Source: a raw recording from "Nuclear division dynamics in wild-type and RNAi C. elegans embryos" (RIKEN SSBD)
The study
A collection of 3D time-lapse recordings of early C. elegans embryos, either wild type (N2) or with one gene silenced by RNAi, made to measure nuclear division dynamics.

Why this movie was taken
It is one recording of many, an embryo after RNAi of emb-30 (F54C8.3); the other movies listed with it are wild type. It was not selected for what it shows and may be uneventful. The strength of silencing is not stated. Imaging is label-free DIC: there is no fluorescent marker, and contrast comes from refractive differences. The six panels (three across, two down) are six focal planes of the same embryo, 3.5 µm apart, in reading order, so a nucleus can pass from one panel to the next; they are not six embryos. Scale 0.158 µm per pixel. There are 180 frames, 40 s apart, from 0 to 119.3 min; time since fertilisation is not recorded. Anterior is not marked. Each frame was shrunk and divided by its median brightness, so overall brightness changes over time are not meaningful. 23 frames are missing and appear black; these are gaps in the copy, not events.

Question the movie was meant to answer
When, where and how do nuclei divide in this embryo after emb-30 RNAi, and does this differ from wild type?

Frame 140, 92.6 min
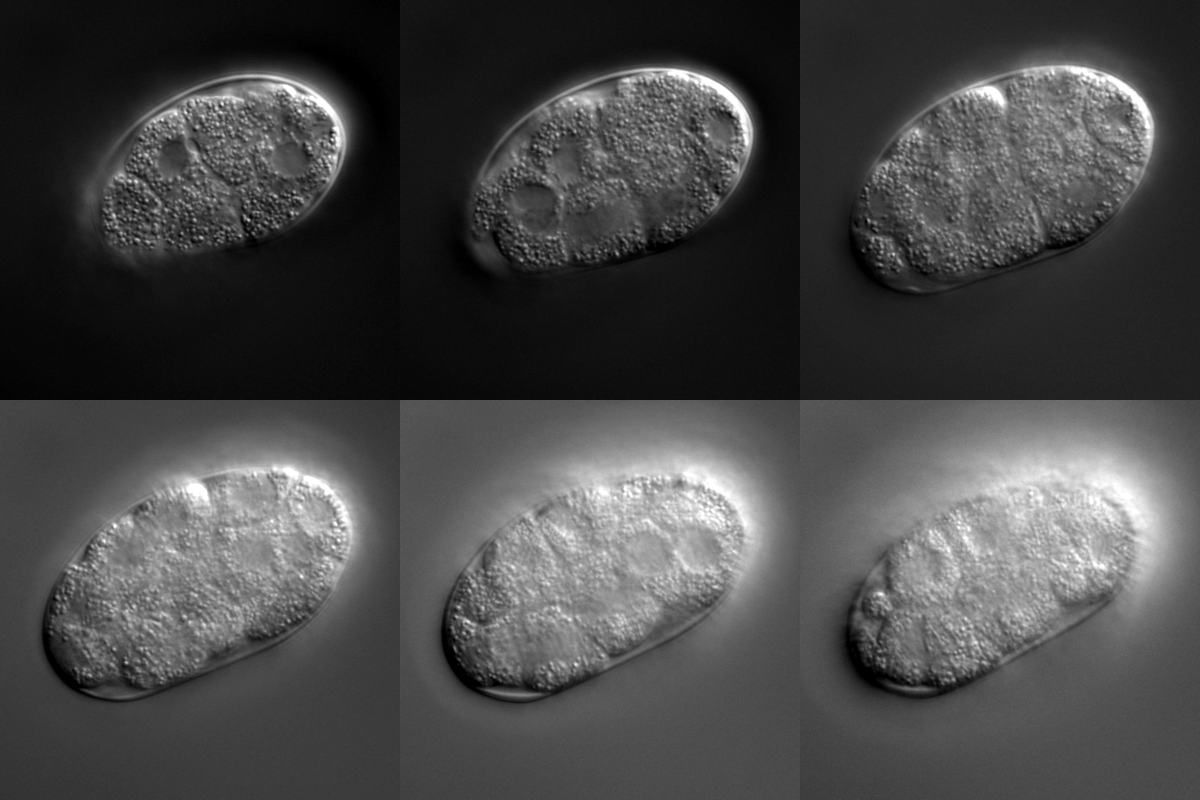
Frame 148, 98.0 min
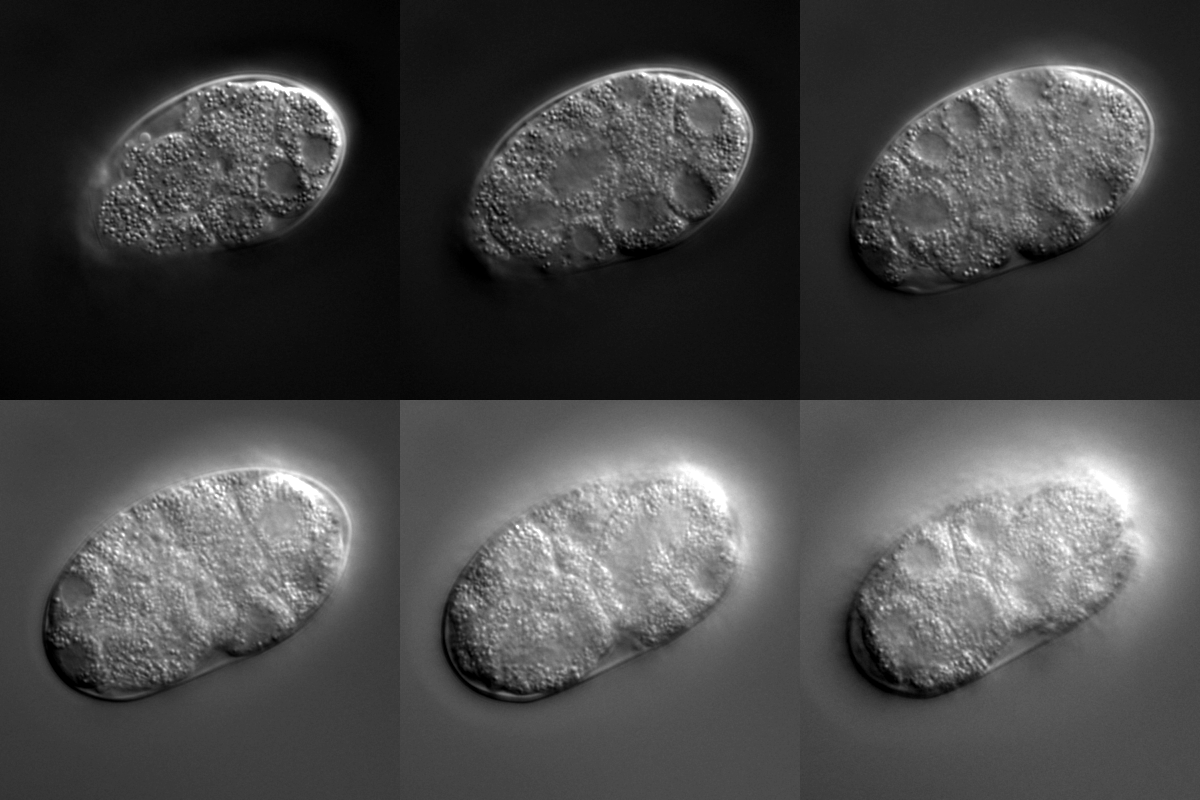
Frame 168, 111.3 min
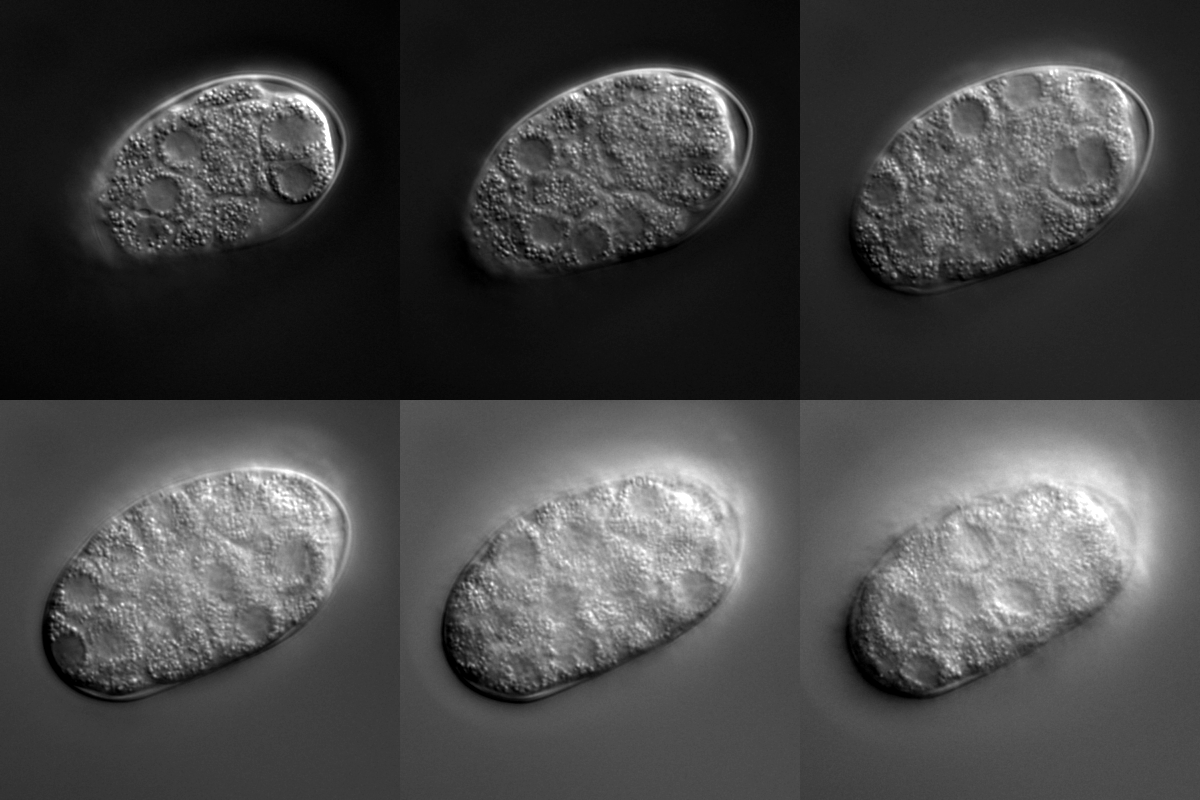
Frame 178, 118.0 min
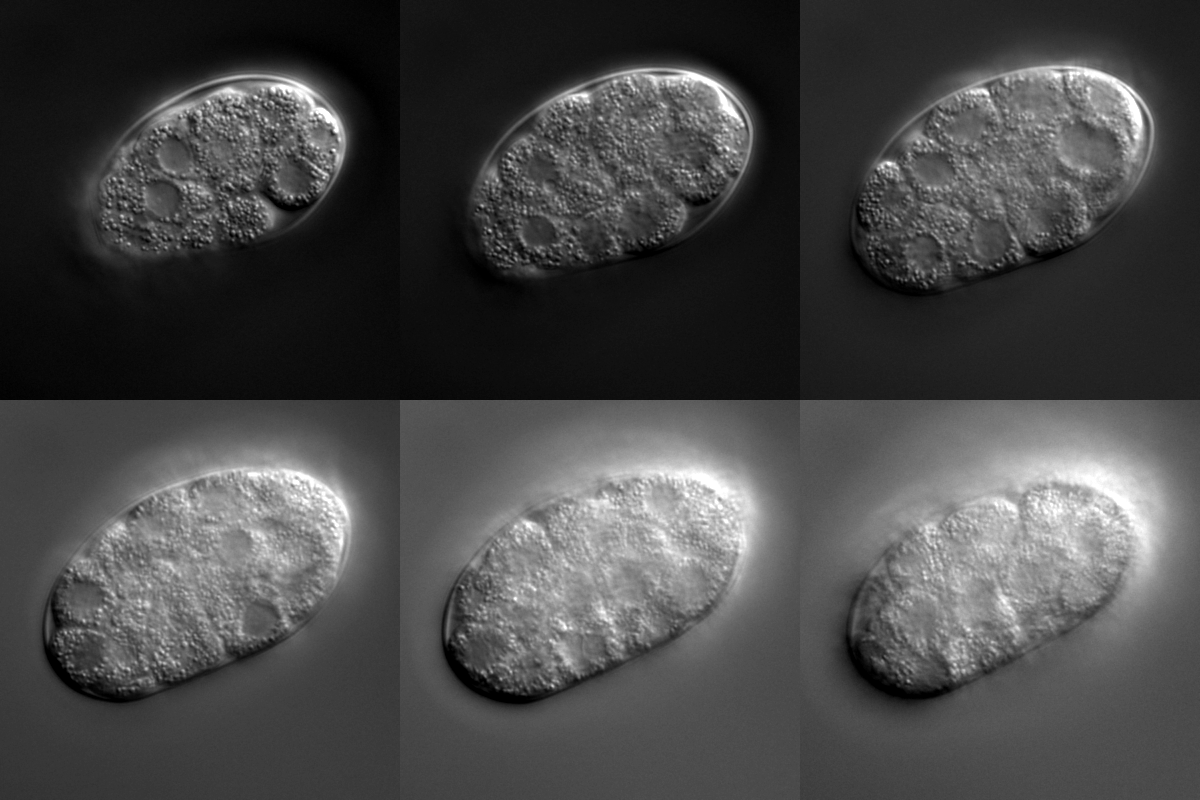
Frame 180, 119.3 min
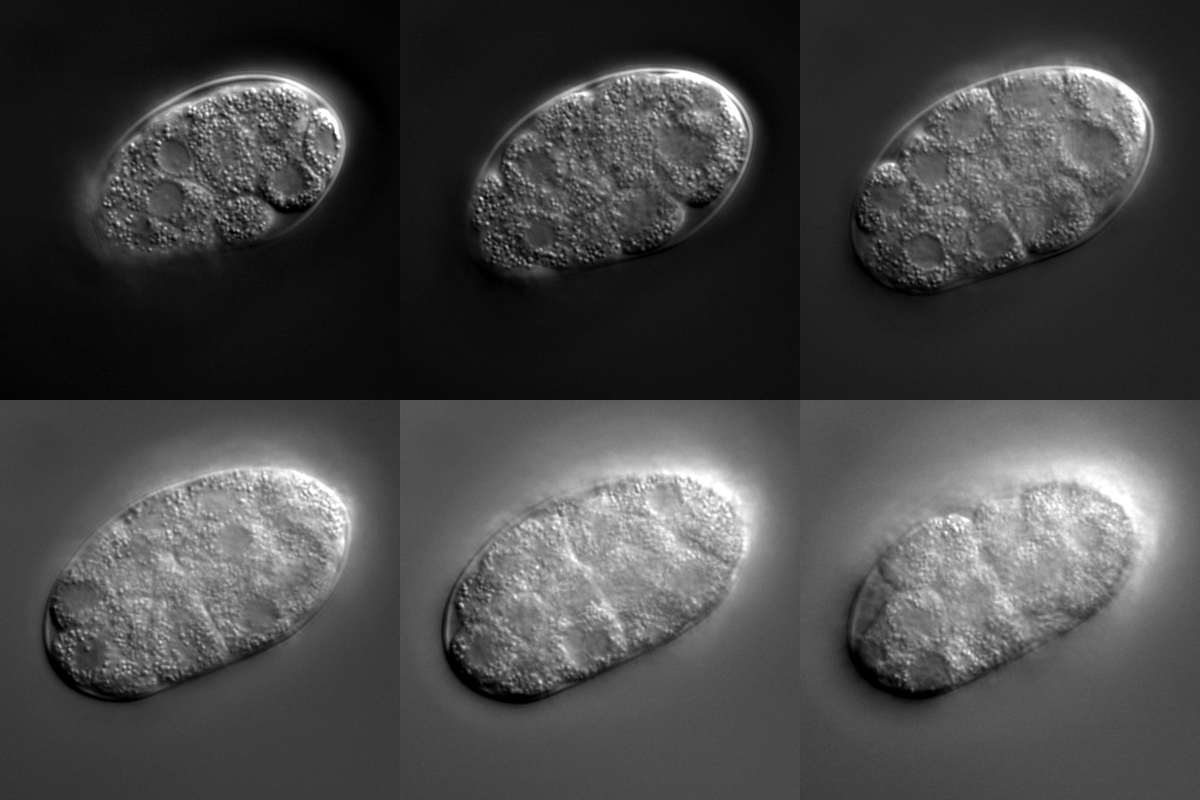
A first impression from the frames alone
Presumed E emerges from its long mitosis with two nuclei pressed together across a straight partition. Seen: two smooth nuclei are tightly apposed at about 93-95 min, and an apposed pair in one cell is seen again at 107-116 min, with no cell boundary traced between the nuclei. Inference: chromosomes separated too little, or a furrow failed or regressed, so both nuclear masses re-formed in one cell. A simple slippage without chromosome separation would be expected to give one nucleus or many small ones, so two similar nuclei suggest partial anaphase. A late furrow that left both nuclei on one side also remains possible, because an anucleate-looking granular region lies in front of the pair.

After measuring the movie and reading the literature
One slow-dividing worm cell ends with two nuclei
In one embryo treated to silence the cell-division gene emb-30, one cell stayed in division for about half an hour instead of a few minutes and then showed two nuclei pressed flat together, probably inside one cell, though no membrane or chromosome marker was present to prove it.

What could not be tested comes first. This is 1 cell in 1 embryo, in label-free DIC. No chromosome or membrane marker exists, no second emb-30 movie is available, and my numerical test of the line between the nuclei was inconclusive.

The cell is the posterior daughter of EMS, presumed E, traced from the EMS division. Its nucleus breaks down at about 63 min, and a clear spindle zone stays in it until about 92 min. The one wild-type cell I timed took about 3-4 min; the presumed sister MS here took roughly 14-18 min. Long mitosis is expected from weakened anaphase-promoting complex (established knowledge), but the cause is not tested here.

From 92.6 to 96 min two smooth nuclei replace that spindle, flattened together along one line. A pair is seen again in plane 3 at 107-116 min. Between these views each plane shows one nucleus and two frames are black, so their identity is inferred. In 7 of 7 measured frames the granular gap is 0.5 µm or less. The one wild-type sister pair measured, at two times, gave 4.7 and 5.2 µm with a membrane; a second followed division shows a membrane by eye. Two other wild-type measurements are withdrawn because the nuclei were not traced as sisters. A neighbouring pair in this embryo, 1.7 µm apart, later proved separate, so a small gap alone is not proof of one cell.

Is the line a cell membrane? The cell outline passes it without a visible notch, and it is not seen at f177-180 while the shared clear area remains sharp. The ridge score falls too, but it is equally low at f163 with the pair present, and its sign flips, so the images carry this point. I put shared cytoplasm at about 75%.

Could processing have made this? The frames are single planes, not projections, and local contrast scaling does not create a pair. But planes are 3.5 µm apart, the frames measured were those where the pair was best seen, points were placed by hand, and a membrane tilted to the plane could be missed.

Mechanism is open. Partial anaphase, slippage around two chromosome clumps, or one folded nucleus would look alike. A boundary in front of the pair sets off a granular block with no nucleus in planes 1-2, so an off-centre furrow is as likely as a failed one.

The nearest paper opened is cyb-3(RNAi), with furrowing over unsegregated chromosomes (PMC2991249). What remains new is this single instance.

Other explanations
1. Ordinary Ea/Ep with a membrane between them. For: a straight line; the line's loss rests on images only, 4 frames. Against: the one measured WT sister pair has 4.7-5.2 µm of granules plus membrane, here 0-0.5 µm; no notch seen. About 15%.
2. Off-centre furrow leaving both nuclei posterior and an anucleate-looking anterior piece. For: a boundary appears left of the pair at f137-143, and the granular block in front shows no nucleus in planes 1-2 through f167. Against: its ancestry and deeper planes are unresolved, and faint clear patches appear in it at f177-180. It still leaves a binucleate cell. Given shared cytoplasm, off-centre and failed/regressed furrow are about equally likely.
3. Slippage with envelopes around two chromosome clumps, or one nucleus folded into two lobes. The area measure merges both into one smooth component (47.9 µm² from either seed), so it cannot tell these apart. About 35-40% as the chromosome-level mechanism.
4. Nuclei of two different cells overlapping in depth. Against: both sharp in one plane with a shared rim. About 10%.

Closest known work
Nearest opened: PMC2991249 (passages opened), cyb-3(RNAi) C. elegans embryos. Prophase and prometaphase are 2-3 times longer, anaphase does not occur, and the furrow ingresses and often "cuts" unsegregated chromosomes. Same: long mitosis, then exit and furrowing without proper segregation. Differs: another gene; chromosomes stay condensed; the passages opened describe no binucleate E cell or paired nuclei. Left as new: only the instance, an apposed nuclear pair in one presumed E cell after emb-30 RNAi.
PMC1847674 (passages opened): APC/C subunits including emb-30; weak loss gives polarity defects, strong loss meiotic arrest; no later-blastomere binucleation in the passages opened. It cites Furuta 2000 (EMB-30/APC4, metaphase-to-anaphase) and Rappleye 2002, which were not returned and not read; either could already describe this.
PMC4171520 (passages opened): protease-dead separase; the passages read do not describe this.
PMC9340479 (abstract only): prolonged metaphase arrest, with some mammalian cells skipping cytokinesis and entering G1 with unsegregated chromosomes; the study is in fission yeast. Same general class.
PMC10355831 (abstract only): PLK-1 and envelope disassembly uniting parental genomes in the zygote; there the nuclei are pronuclei, a different origin.

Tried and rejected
The texture-threshold area failed for ordinary nuclei and the pre-mitotic E nucleus (None or tiny values), so I make no ploidy or size claim. The first line-contrast profile (bottom row) was too noisy to show whether the line continues into cytoplasm. The ridge score is inconclusive: low while the pair is present at f161-163, and its sign flips. The wt_N2_030221_01 gap measurements are withdrawn as sister controls. A stacked posterior pair in plane 1 at f152-167 (gap 1.7 µm at f158) looked like a second case, but at f171-180 the lower nucleus lies in its own lobe; it is not counted, and it warns that the gap can be small between nuclei that later prove separate in this embryo.

